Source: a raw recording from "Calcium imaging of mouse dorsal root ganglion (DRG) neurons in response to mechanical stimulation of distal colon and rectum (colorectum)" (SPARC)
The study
Colorectum, spinal nerves and DRGs (T12 to S1) are kept alive ex vivo, still connected. The colorectum is distended, sheared by fluid flow, then perfused with chemicals, to characterise its sensory neurons and locate them among the ganglia.

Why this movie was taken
It is one of many routine recordings across ganglia, mice and stimuli, not chosen for what it shows. It films the T13 DRG of a male mouse, 18.1 weeks, zymosan group. The stimulus, read from the file name, is probably graded distension (steps from 15 to 60 mmHg); onset times are not recorded. VGLUT2 sensory neurons express the calcium indicator GCaMP6f (brighter when calcium rises); few of a ganglion's neurons serve the colon. Widefield. Top: fluorescence as deposited, reduced in size. Bottom: same field, aligned, each spot's rise over baseline relative to its surroundings (black none, white 5%), lightly smoothed; it hides field-wide changes, and focus shifts, movement or debris can light it up; rings or crescents during tissue shifts are probably dust. 175 frames, one in 12 kept, about 35 s (timing inferred from this mouse's other recordings); brief events can be missed. Scale unknown.

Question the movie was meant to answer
Do any neurons in this ganglion change fluorescence during the recording, and if so where and when?

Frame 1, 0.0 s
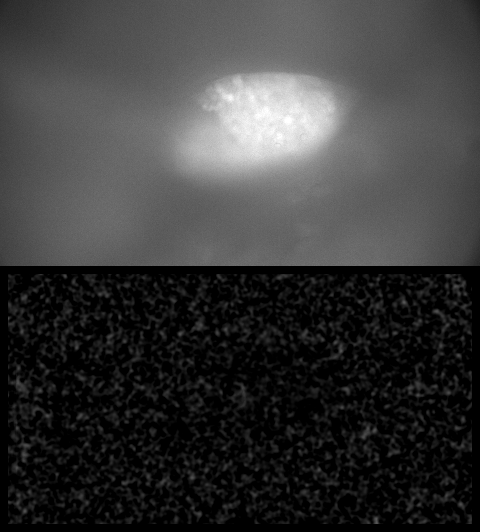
The T13 ganglion is at rest, or at least no neuron in it stands out above its baseline: the change map holds only faint speckle, with no compact spot the size of a cell body. The glowing oval is the ganglion, packed with the rounded cell bodies of VGLUT2 (glutamatergic) sensory neurons. Somata are resolvable across its upper part and loosely clustered at one end, while the blurred flank is probably ganglion or root lying deeper. A few somata look brighter, but in a single frame that could be more GCaMP6f, better focus or higher resting calcium, so it isn't evidence of firing.

Each neuron sends one axon that splits, one branch to the periphery and the other to the spinal cord. From other work, stretching the colorectum opens mechanically gated channels in afferent endings. Spikes then travel up the splanchnic nerve and invade the soma, where voltage-gated channels admit calcium and GCaMP6f brightens within a fraction of a second.

Distension, if that is the stimulus, tests which somata serve the gut and at what pressure. Few should respond. Zymosan is used to inflame or sensitise the colon, and it may lower thresholds, but one recording cannot show that.

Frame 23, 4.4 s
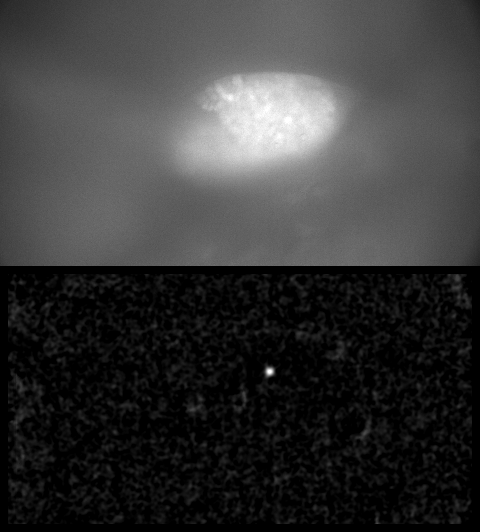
One sensory neuron in the well-focused middle of the ganglion has become active. Its soma lifts off baseline at 2.8 to 3.0 s, is clear by 3.6 s and nears the top of the 5% scale by 4.4 s, while its neighbours stay flat. A compact, stationary, cell-sized spot that keeps brightening fits calcium entry better than tissue movement, which should disturb many cell edges together. The faint arcs elsewhere persist without growing and are probably dust.

The climb over more than a second suggests a train of spikes rather than one: each lets in calcium through voltage-gated channels faster than pumps and buffers clear it, so the GCaMP6f signal accumulates. The spikes themselves are not resolved. The cell barely stands out in the raw image, where it gains only about 6 to 7% on its surroundings, because out-of-focus glow from other somata dilutes its rise.

The ganglion has not moved, as it might if a distending colon tugged on its nerves, so nothing yet marks a stimulus. Spontaneous firing is at least as likely as an answer to stretch.

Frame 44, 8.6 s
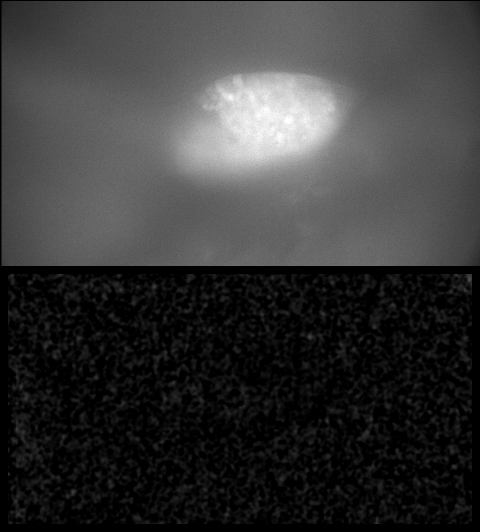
The active neuron has stopped firing, or nearly so, and is clearing its calcium. Its signal peaks at about 4.6 s, halves by 5.4 s, is about a third by 5.8 s and is indistinguishable from its neighbours soon after 7 s. The whole transient lasted roughly four seconds. A rise and smooth fall confined to one stationary soma strengthens the case for a real calcium signal.

Once spikes cease, voltage-gated channels close, and membrane pumps, Na⁺/Ca²⁺ exchange, the ER and mitochondria remove the calcium. GCaMP6f then releases its bound calcium and dims, so the fading lags the end of firing, which probably came around 4.6 to 5 s.

The ganglion is first displaced at about 5.8 s, by a small fraction of a soma's width, and is still held there at 8.6 s. The colon is probably pulling it through the attached nerves: another distension recording of this ganglion shifts at nearly the same moment, while its shear-flow recordings show no such hold. If so, this is the first pressure step, and the neuron began firing almost three seconds before it. Its burst was then probably spontaneous. No soma clearly responds to the pull so far.

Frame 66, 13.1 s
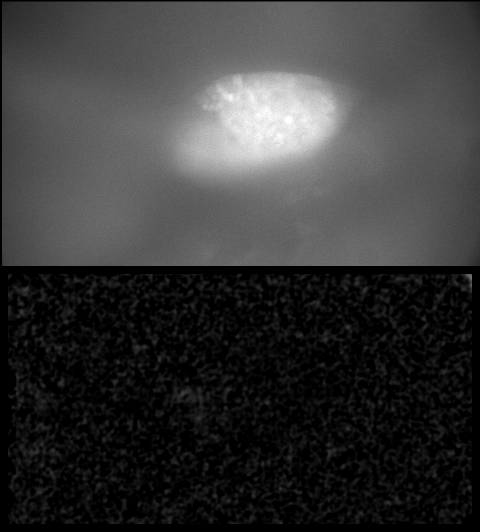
No soma shows a convincing calcium rise between 8.6 and 13.1 s, and the neuron that fired earlier stays at baseline while the ganglion is released and pulled again. The first small displacement ends abruptly at about 10.3 s, some four and a half seconds after it became visible, and a second begins at about 11.9 s and is growing. In this laboratory's published preparation the colorectum is distended in 5-second steps of 15, 30, 45 and 60 mmHg [PMC6513768], so these are probably the end of the first step and the start of the second. The first step recruited no detectable neuron. Isolated spikes could still be missed, since each admits little calcium and out-of-focus glow dilutes the signal.

The only local change is a weak, diffuse brightening along the edge of the ganglion's blurred flank, from about 10.5 s. It is broader than a soma, changes outline, builds to no clear peak and begins with the release. A slight tissue or focus shift across that steep brightness edge is the likeliest cause; a deep active neuron, blurred by overlying tissue, is possible but unsupported.

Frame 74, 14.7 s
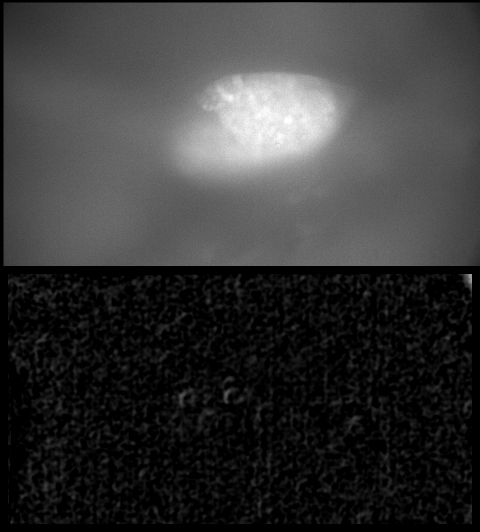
No sensory neuron shows a convincing calcium rise between 13.1 and 14.7 s, and the cell that fired earlier stays at baseline, although the ganglion is being pulled further. The displacement that began at about 11.9 s keeps growing, to roughly half a soma's width by 14.7 s, already twice that of the first hold. From about 13.7 s, paired crescents sharpen on and beside the blurred flank, with a fainter arc beyond the ganglion's far side. They open the same way and strengthen together. Calcium filling a soma should brighten a compact disc, so these are more likely dust outlines exposed as the tissue shifts. The image border moves while the ganglion stays in place, because the movie has been aligned to the tissue.

The diffuse flank glow breaks up as the crescents emerge, which weakens the deep-neuron explanation further.

The larger pull fits a second, stronger pressure step, and a gradual rise suggests a colon wall that keeps yielding after the pressure is applied. If that is right, this step too has so far recruited no detectable neuron; flow or handling would be less likely to repeat on this schedule.

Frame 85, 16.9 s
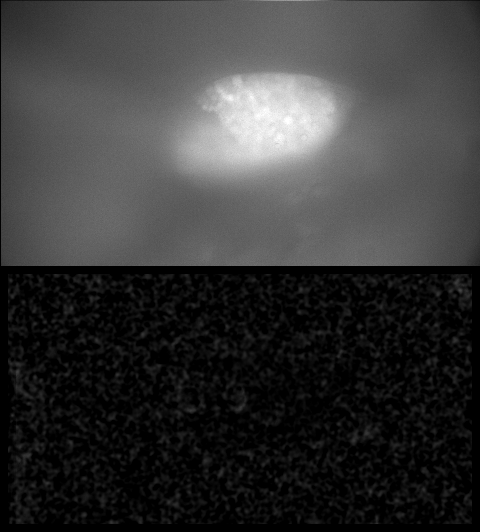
No sensory neuron shows a convincing calcium rise between 14.7 and 16.9 s, and the cell that fired earlier stays at baseline. What changes is the ganglion's position: it holds its displacement until about 16.5 s, then springs nearly all the way back by 16.9 s. The paired crescents persist until then and fade together as the aligned image border jumps, leaving only faint arcs that seem to face the other way. The earlier soma took about two seconds to clear its calcium, so a joint disappearance within 0.4 s, with apparent reversal, fits dust outlines far better than neurons. Another faint arc at 15.5 to 16.1 s, well outside the ganglion where no somata are expected, supports this.

The hold lasted just under five seconds, and the releases of the first and second holds are about 6.5 s apart. That regularity fits timed pressure steps of 5 s with a short pause between them, the colon letting go of the ganglion as it empties. The second step therefore probably came and went without a detectable burst, either to its pressure or to its release so far, though isolated spikes could be missed.

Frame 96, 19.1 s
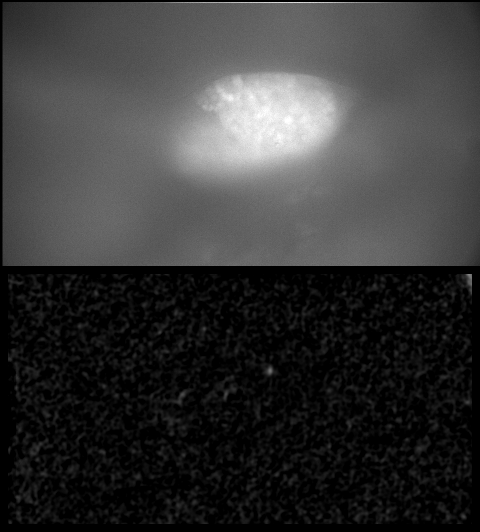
The mid-ganglion neuron that fired at 3 to 5 s is taking up calcium again. Its soma is at baseline to 18.3 s, shows a bare hint at 18.7 s and a compact, cell-sized spot at 19.1 s, about a third of the way up the 5% scale and centred on the same soma as before. A short new spike train is probably opening its voltage-gated channels, so its silence in between was not a loss of excitability.

The timing calls for some caution. The ganglion is displaced for a third time between 18.3 and 18.5 s: the image border moves, and the paired crescents beside the flank reappear facing their earlier way. Movement could brighten a soma, but this spot is a filled disc, the raw image brightens there by about 2.5%, and the similar second displacement lit no such spot. A decay over about a second would support calcium.

The pull is probably the third pressure step, so this could be a response to stretch. But the cell ignored the first two steps and earlier fired before any movement, so coincidence with a spontaneous discharge is at least as likely. No other neuron clearly responds.

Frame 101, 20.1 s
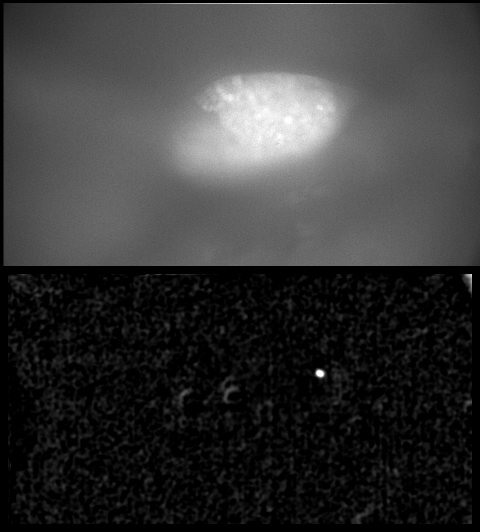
A second sensory neuron has fired a strong burst, at the end of the ganglion opposite the loosely clustered somata. Its soma is at baseline to 19.1 s, just detectable at 19.3 to 19.5 s, clear at 19.7 s, and at the 5% ceiling by 20.1 s, when it also stands out in the raw image, about 12% brighter against its surroundings than at rest. Calcium probably entered through voltage-gated channels during a dense spike train. This rise is much steeper than the first cell's at 3 to 4.4 s, though a sharper or less buried soma would also look brighter.

The first neuron peaks at about 19.1 to 19.3 s and then fades, halving in roughly 0.7 s, much as its earlier and larger transient did. It fades while the ganglion is still being displaced further, which movement would not predict. A few spikes would explain so small a calcium transient.

The crescents sharpen as the ganglion shifts, yet only these two somata fill in, so movement alone is unlikely. The second burst starts about a second after the third displacement began. Colonic stretch could drive it, but this neuron answered neither of the two earlier pulls.

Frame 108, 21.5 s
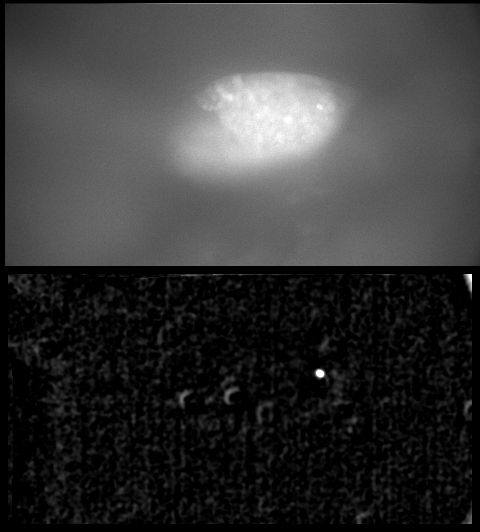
The second neuron still holds a high calcium load. Its soma stays at or above the 5% ceiling of the change map from 20.1 to 21.5 s, and the raw image, which has no such ceiling, shows it climbing to about 15% over its resting contrast by 20.5 s and then staying nearly level. The first cell began to fade as soon as it peaked, so this one probably kept firing, with calcium entry roughly matching removal by pumps and buffers. A very large load that saturates the indicator could also hold the signal flat for a while.

The ganglion keeps being drawn slowly further, the flank crescents strengthen, and weak arcs and a partial ring appear elsewhere, probably more dust outlines. The soma stays compact and filled throughout, so movement alone is unlikely to explain it.

Sustained discharge would suit a slowly adapting stretch afferent if pressure is being held, but that is a guess. The first responder shows no more than a faint flicker near 20.9 s, too weak to separate from noise, and no other soma clearly joins in, so any recruitment here is sparse.

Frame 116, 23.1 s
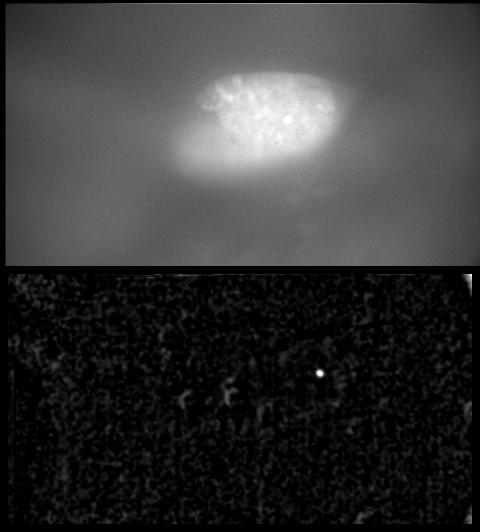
The second neuron is now losing calcium, so its spiking has slowed or stopped. Its raw contrast, level at about 15% until about 22 s, falls to 11% by 22.5 s and 8% by 23.1 s, and the saturated core of its spot in the change map shrinks with it. In the raw image the cell has nearly blended back among its neighbours. Those neighbours remain equally sharp, including the bright mid-ganglion soma, so lost focus is an unlikely cause. Pumps, exchangers and internal stores are removing calcium faster than it enters.

The plateau of more than a second and a half before the fall favours continued firing to about 22 s, because this cell's signal then halves in little over a second once entry slackens. Slow release of calcium from a saturated indicator could lengthen it somewhat.

The ganglion is still fully displaced at 23.1 s, so the decline began while the pull was being held. If this neuron does sense the colon, it is adapting to a maintained stretch; if it does not, its burst simply ended. No other soma clearly responds.

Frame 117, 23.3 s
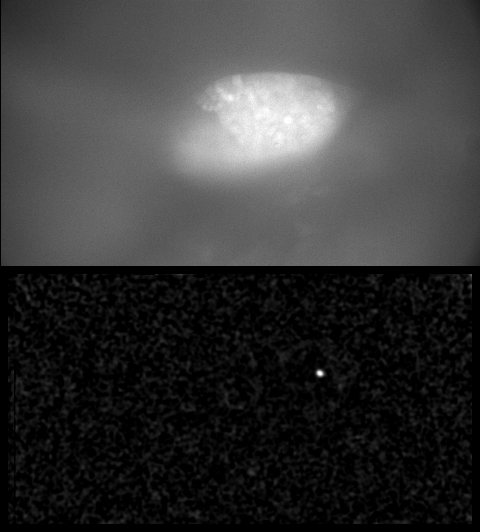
The ganglion springs back abruptly, while the second neuron keeps clearing its calcium without a jump. Within 0.2 s the aligned image border returns most of the way to its starting position and both flank crescents vanish, yet that soma remains a compact, filled spot, still near the 5% ceiling at its centre. Dust outlines that depend on displacement should disappear together this way; calcium inside a cell has to be pumped out or sequestered, which takes longer. The soma's persistence is therefore good evidence that its signal is not produced by the shift.

In the raw image its contrast slips only from about 8% to 7%, continuing the decline that started about a second before the recoil. The release therefore did not start the fall in calcium.

The hold lasted just under five seconds and ended about 6.5 s after the previous release, so this is probably the end of a third pressure step, with tension passing off along the nerves as the colon empties. No other soma clearly responds.

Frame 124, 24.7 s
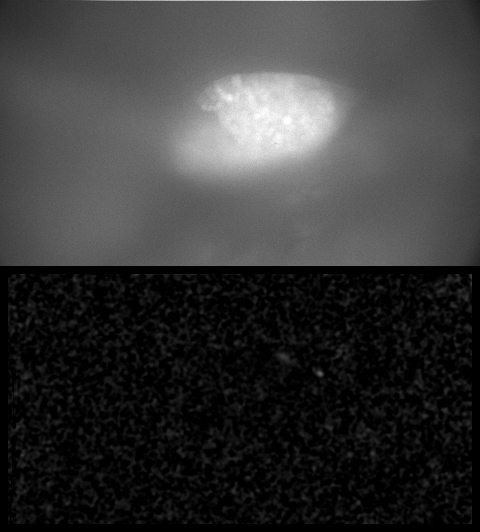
The second neuron is still unloading its calcium, so its firing has stopped or become sparse. Its soma is near the 5% ceiling at 23.3 s, dimmer by 23.7 s, less than half as bright by 24.1 s and only modestly above the speckle at 24.7 s; the raw contrast falls from about 7% to 2% over the same time. The fall is smooth, confined to one stationary cell, and continues without the flank crescents, as expected when pumps, exchangers and internal stores outpace calcium entry.

Halving in about a second makes slow clearance of one early burst a weak account of the plateau; continued spiking until roughly 22 s fits better. Because the decline was under way about a second before the recoil, release of the stretch cannot have started it. Adaptation during the hold, or a burst unrelated to the colon, remain the candidates.

From 24.1 s a faint patch lingers in the upper middle of the ganglion. It is broader than a soma and changes outline, so a slight focus or tissue shift is likelier than a deep neuron filling with calcium.

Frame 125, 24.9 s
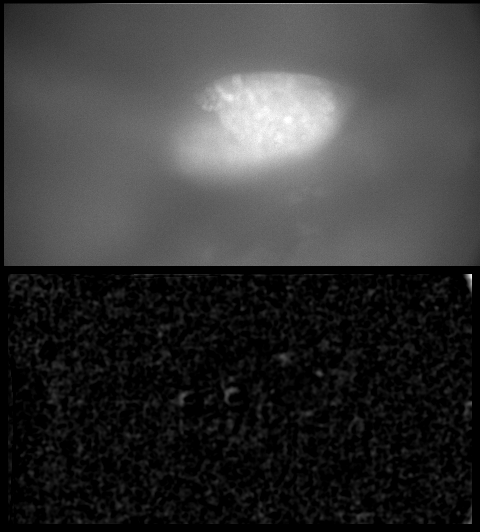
The ganglion has been displaced again, abruptly, while the second neuron is close to finishing its calcium clearance. Within 0.2 s the aligned image border jumps and paired crescents reappear beside the flank, as dust outlines would when the tissue shifts beneath them. This fourth pull comes about a second and a half after the last release and is the sharpest onset so far, as expected if the last and highest pressure step, 60 mmHg in the published protocol [PMC6513768], has begun. The second neuron's soma does not rebrighten with the jump. It is only a faint dot, slightly dimmer than at 24.7 s, so pumps and internal stores have probably removed most of its load and any firing is sparse.

Displacement alone therefore does not reproduce that cell's bright signal. Whether a pull also triggers firing can't be judged yet: its burst became detectable about a second after the third displacement began, so the next second or two is the useful comparison.

The faint patch in the upper middle stays in place through the jump and looks a little more compact, but it has no clear soma outline or steady rise.

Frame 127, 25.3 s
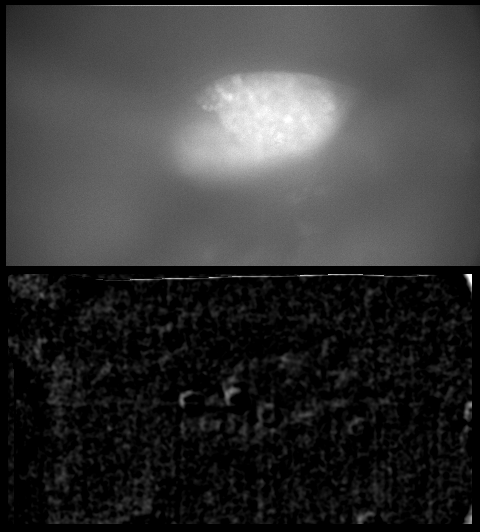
The ganglion is being displaced further, and no sensory neuron is visibly taking up calcium with the movement. The aligned image border steps again at 25.1 and 25.3 s, already beyond the third hold, the flank crescents strengthen, and faint partial rings and straight bands join them. Straight bands cannot be cell bodies. They are probably fixed camera pattern and dust, exposed as the tissue moves beneath them.

The second neuron has all but finished its detectable calcium clearance: its faint dot at 24.9 s weakens at 25.1 s and is lost in the speckle by 25.3 s, although this noisier background could hide a small remainder. Its return to baseline during a growing shift again separates its burst from displacement.

The upper-middle patch spreads and dims instead of filling a soma, which weakens the idea of a faintly active neuron there.

Only about half a second has passed since the jump, too soon to tell whether this pull, probably the strongest step of distension, will trigger another burst.

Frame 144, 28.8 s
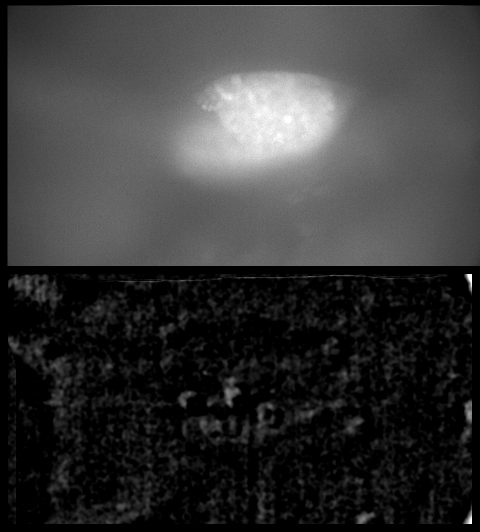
No sensory neuron shows a convincing calcium rise between 25.3 and 28.8 s, and both earlier responders stay at baseline, although this is the largest pull of the recording. The ganglion creeps further until about 27.7 s and is then held, by now displaced roughly a soma's width, while the paired flank marks persist with partial rings and bands around them. One mark becomes broader and less crescent-like, but its outline is irregular and it shows no calcium-like rise and decay, so shifted dust still fits better than a filling soma. The upper-middle patch is gone, with no soma ever resolved there.

This completes the comparison set up at 24.9 s. The second neuron's burst appeared about a second after the third displacement, yet nearly four seconds into a stronger one no detectable burst has followed. In this laboratory's lumbosacral recordings, low-threshold stretch afferents answered all four pressures and high-threshold ones answered 30 mmHg and above [PMC6513768]; firing on one step and silence on a higher one fits neither. Fatigue or desensitisation could explain the silence, but a burst unrelated to distension is simpler.

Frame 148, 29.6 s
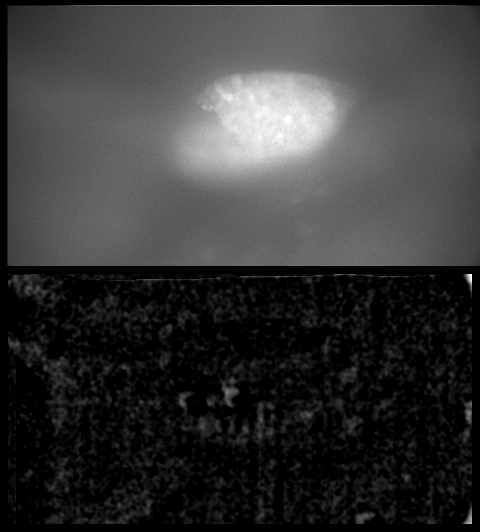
No sensory neuron shows a convincing calcium rise between 28.8 and 29.6 s, and both earlier responders remain at baseline. The ganglion is still held at its greatest displacement: the aligned image border does not move between 28.8 and 29.6 s. The flank crescents, partial rings and bands thin together by 29.6 s, but the map averages neighbouring moments, so this slight fading does not show that the tissue has begun to ease back. Marks spread across and beyond the flank losing contrast together fit tissue moving relative to dust better than several neurons clearing calcium at once.

The broad mark noted at 28.8 s also narrows slightly without ever filling a soma, which further supports that reading.

Almost five seconds of what is probably the highest pressure step have therefore not driven detectable firing in either responder. That argues against either being an ordinary stretch afferent of the colon, although a desensitised ending could also stay silent and sparse spikes could be missed.

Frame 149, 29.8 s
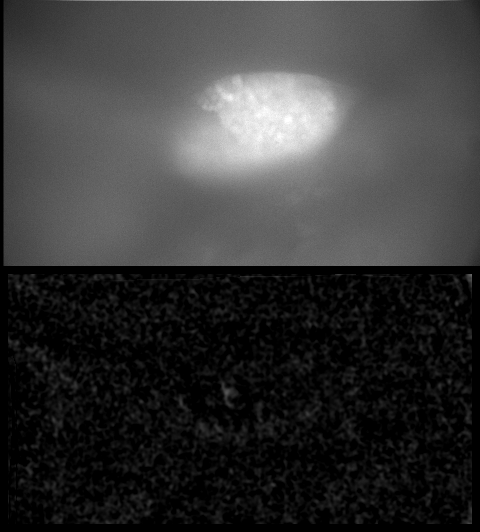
The ganglion recoils abruptly, ending a displacement of nearly five seconds in which no sensory neuron showed a detectable calcium burst. Within 0.2 s the aligned image border jumps back more than halfway, and the flank crescents, partial rings and bands almost vanish together. The broad mark beside the flank shrinks to a faint remnant with the others; the second neuron's soma, by contrast, stayed bright through the recoil at 23.3 s, so this mark fits dust rather than a calcium-loaded cell.

This is the fourth hold and release, after roughly 5.8 to 10.2 s, 11.9 to 16.6 s and 18.3 to 23.2 s. Each lasted just under five seconds, each pulled the ganglion further than the one before, and the releases come about 6.5 s apart. A second distension recording of this ganglion moves on the same schedule, and its shear-flow recordings do not. Four growing 5-second steps are the published distension protocol [PMC6513768], so the ganglion is almost certainly being pulled by the distending colon through its nerves. Only the third hold accompanied bursts, so firing did not follow pressure. Neither earlier responder brightens now, but a delayed response to the release can't yet be excluded.

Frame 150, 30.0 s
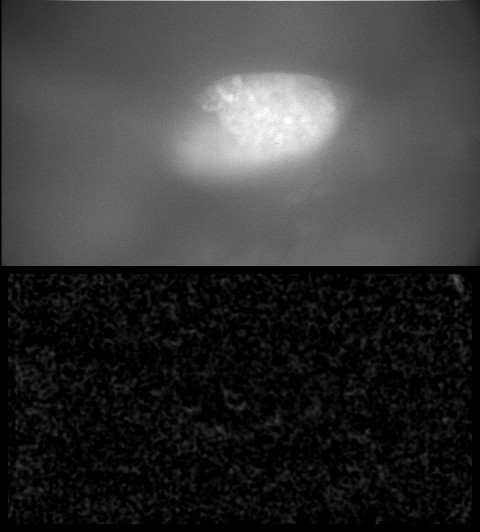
The ganglion finishes its recoil, and no sensory neuron answers the release so far. The aligned image border moves a little further in the same direction by 30.0 s, a smaller step than the jump at 29.8 s. The remnant beside the flank fades into the speckle with it. Losing that mark within 0.2 s, in step with the last of the movement, fits shifted dust; the second neuron took more than a second to clear its calcium. A faint streak in the far corner lies well outside the ganglion, where no somata are expected, so it is probably an edge effect of the shift.

Both earlier responders stay at baseline, now against a quieter background in which a modest calcium rise would be easier to detect. Sparse spikes could still be missed, and 0.2 to 0.4 s is too short to exclude a delayed response, since the second neuron's burst became detectable about a second after its shift.

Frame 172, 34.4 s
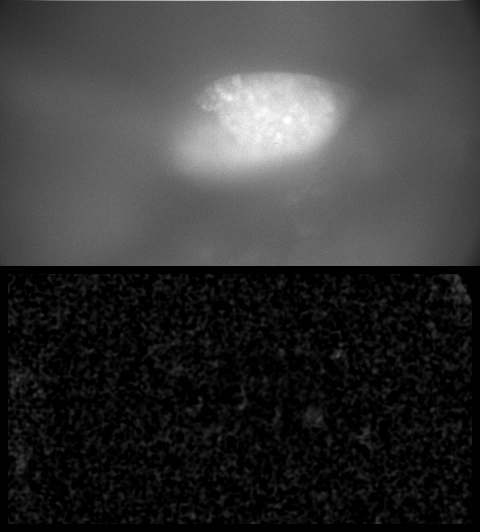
The second neuron fires again, briefly, more than three seconds after the last recoil. Its soma is at baseline at 33.0 s, shows a hint at 33.2 s, a compact filled spot at 33.4 to 33.6 s, and fades through 33.8 and 34.0 s to the speckle by 34.4 s. The spot is centred on the same cell that carried the large burst, and the raw image brightens there by about 4.5%, so debris or noise is unlikely. A few spikes would admit this much calcium through voltage-gated channels, and the fall by half in about 0.4 s shows how quickly this cell can clear a small load. Its earlier plateau therefore needed continued firing.

The ganglion is at its released position throughout, with only faint arcs beside the flank, so no pull accompanies this discharge. The neuron can evidently fire without a distension step, which makes spontaneous activity, or input from somewhere other than the stretched colon, more likely for its first burst too. The mid-ganglion neuron stays at baseline.

Nearer the ganglion's lower margin, a soft patch present since the fourth pull persists at 34.4 s. It is broader than a focused soma. A deep neuron blurred by overlying tissue could look like this, but a small change in focus or resting position after the pull is likelier.

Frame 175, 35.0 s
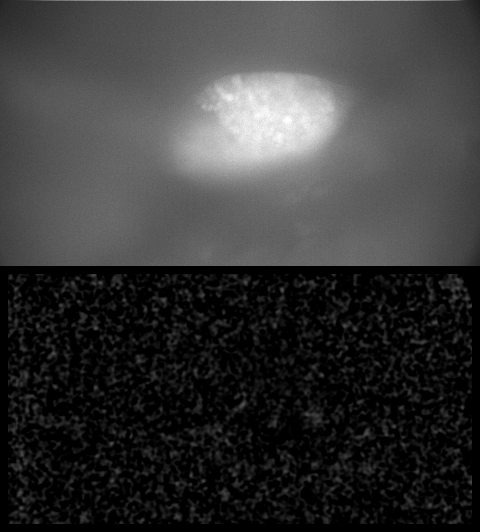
The ganglion ends the recording quiet: no sensory neuron shows a convincing calcium rise between 34.4 and 35.0 s, and the ganglion stays at its released position. The second neuron is a little above the speckle in the very last frame, too briefly to count as a discharge. The soft patch near the lower margin holds at about the same strength to 34.8 s, then blends partly into a background that is grainier at the movie's end, while the somata stay equally sharp. It never sharpened into a soma or built to a peak, so a slight focus or tissue shift is likelier than a deep active neuron, though the movie stops too soon to exclude one.

Across the movie two neurons had calcium transients, each more than once: a mid-ganglion cell at about 3 to 7 s and weakly at 19 s, and a cell at the opposite end from the loose cluster, strongly from 19.4 to 25 s and briefly at 33.5 s. Neither followed the four pulls on the ganglion. If those pulls mark the pressure steps, both cells look more like spontaneously active neurons than graded distension sensors, and neither bears on zymosan sensitisation. Colonic afferents that fired only a few spikes, or lie deeper, could have been missed.

